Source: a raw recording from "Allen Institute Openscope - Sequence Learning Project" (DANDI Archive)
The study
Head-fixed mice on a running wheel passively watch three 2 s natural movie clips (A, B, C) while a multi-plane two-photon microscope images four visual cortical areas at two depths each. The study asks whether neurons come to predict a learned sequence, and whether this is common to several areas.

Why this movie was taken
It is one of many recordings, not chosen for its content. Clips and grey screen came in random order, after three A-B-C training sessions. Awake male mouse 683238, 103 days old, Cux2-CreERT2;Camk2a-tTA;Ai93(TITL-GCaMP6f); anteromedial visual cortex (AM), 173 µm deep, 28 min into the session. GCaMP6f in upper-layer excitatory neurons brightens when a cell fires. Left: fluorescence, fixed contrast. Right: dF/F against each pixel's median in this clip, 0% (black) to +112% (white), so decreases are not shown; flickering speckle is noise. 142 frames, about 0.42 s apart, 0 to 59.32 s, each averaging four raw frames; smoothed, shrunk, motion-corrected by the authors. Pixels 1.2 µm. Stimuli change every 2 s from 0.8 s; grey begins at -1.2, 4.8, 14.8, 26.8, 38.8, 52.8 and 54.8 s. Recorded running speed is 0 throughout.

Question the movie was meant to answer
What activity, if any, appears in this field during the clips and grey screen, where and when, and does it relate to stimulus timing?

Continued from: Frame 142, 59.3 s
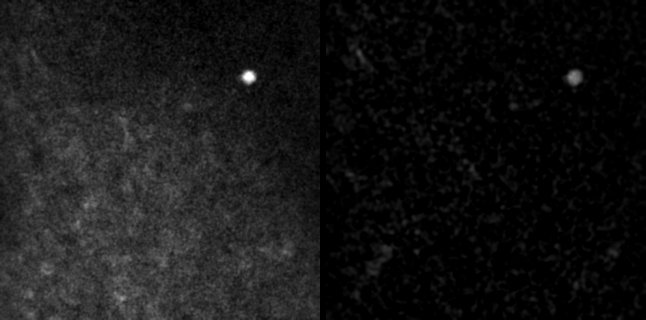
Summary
Upper-layer excitatory neurons in AM combine visual and recurrent input. When they spike, calcium enters and binds GCaMP6f, so brightness reports recent firing. Over this minute firing was sparse, with small, changing sets of cells active in clips and grey.

A few neurons fired in a repeatable order in clip A. An edge soma peaked about 0.8 s after onset, two lower somata at about 1.2 to 1.3 s, a soma near the brightest neuron at 1.4 s, and a mid-field soma at 2.1 s, as the clip ended. The edge, near and mid-field cells did so in all seven A presentations, one lower cell in six; strength varied several-fold.

One neuron dominated in brightness. It was already bursting at 0.0 s, brightened at 6.7 and 18.1 s, and burst at 28.2–28.6, 31.1, 55.1–55.5 and 56.8 s. In the bursts calcium filled much of its dendritic tree, probably through back-propagating spikes. Dendrites went dark within about a second, while the soma took seconds to clear (31.6–37.4 s). Neuropil texture was stable when they went dark, so focus shifts are an unlikely cause.

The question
The movie largely answers this. Activity occurs in sparse somata across the field, plus one neuron with its dendrites, in both clips and grey. Part of it is clearly related to stimulus identity and timing: the clip A sequence is absent as a sequence from B, C and grey and survives shuffling of stimulus labels (p < 0.001). A weak upper-left soma was active in all five B clips. No cell followed C reliably; a far-corner soma fired about 1 s into several C clips, but also in B and grey. The dominant neuron leaned toward grey, with clear rises in three of six grey presentations after 0 s against two of the 23 clips, but delays varied and it was silent in the grey at 38.8 s. Learned prediction is not shown: the order was random here, and there was no comparison with sessions before training.

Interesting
1. The cells driven by A together cover most of its two seconds, like the episodic, precisely timed movie responses reported in V1 (PMC8397750). Confidence is high for the locking, low for the cause: successive scenes, motion or learned sequence could all produce it. The mid-field cell, firing as A ends, could signal its last scene, its disappearance or an expected B. Test: shortened or reordered frames of A, A followed by grey or B, and the same cells before training.

2. Response strength varied while timing held: the middle cells were strong at 0.8, 22.8 and 56.8 s and weak at 34.8 s, largely together. Shared gain from arousal is plausible though the mouse did not run; seven trials give low confidence. Test: pupil size and hour-long trial statistics.

3. The dominant neuron looks filled rather than ring-shaped even when quiet and unsaturated, and it clears calcium slowly. Nuclear accumulation of GCaMP, which can disturb calcium channels (PMC5904127), could make its bursting atypical. Confidence is low to moderate, since one optical section can hide a dark nucleus. The field shows no obvious widespread synchronous events of the epileptiform kind seen in some Ai93 mice, rarely in Cux2 lines (PMC5604087). Test: z-stacks at lower gain, decay times across cells, repeat imaging over days.

4. A knot on one dendrite was bright at 55.5–56.8 s but absent when that dendrite filled at 0.0 and 28.6 s. Another cell's process is more likely than a branch point; confidence is low. Test: faster imaging with a structural label.

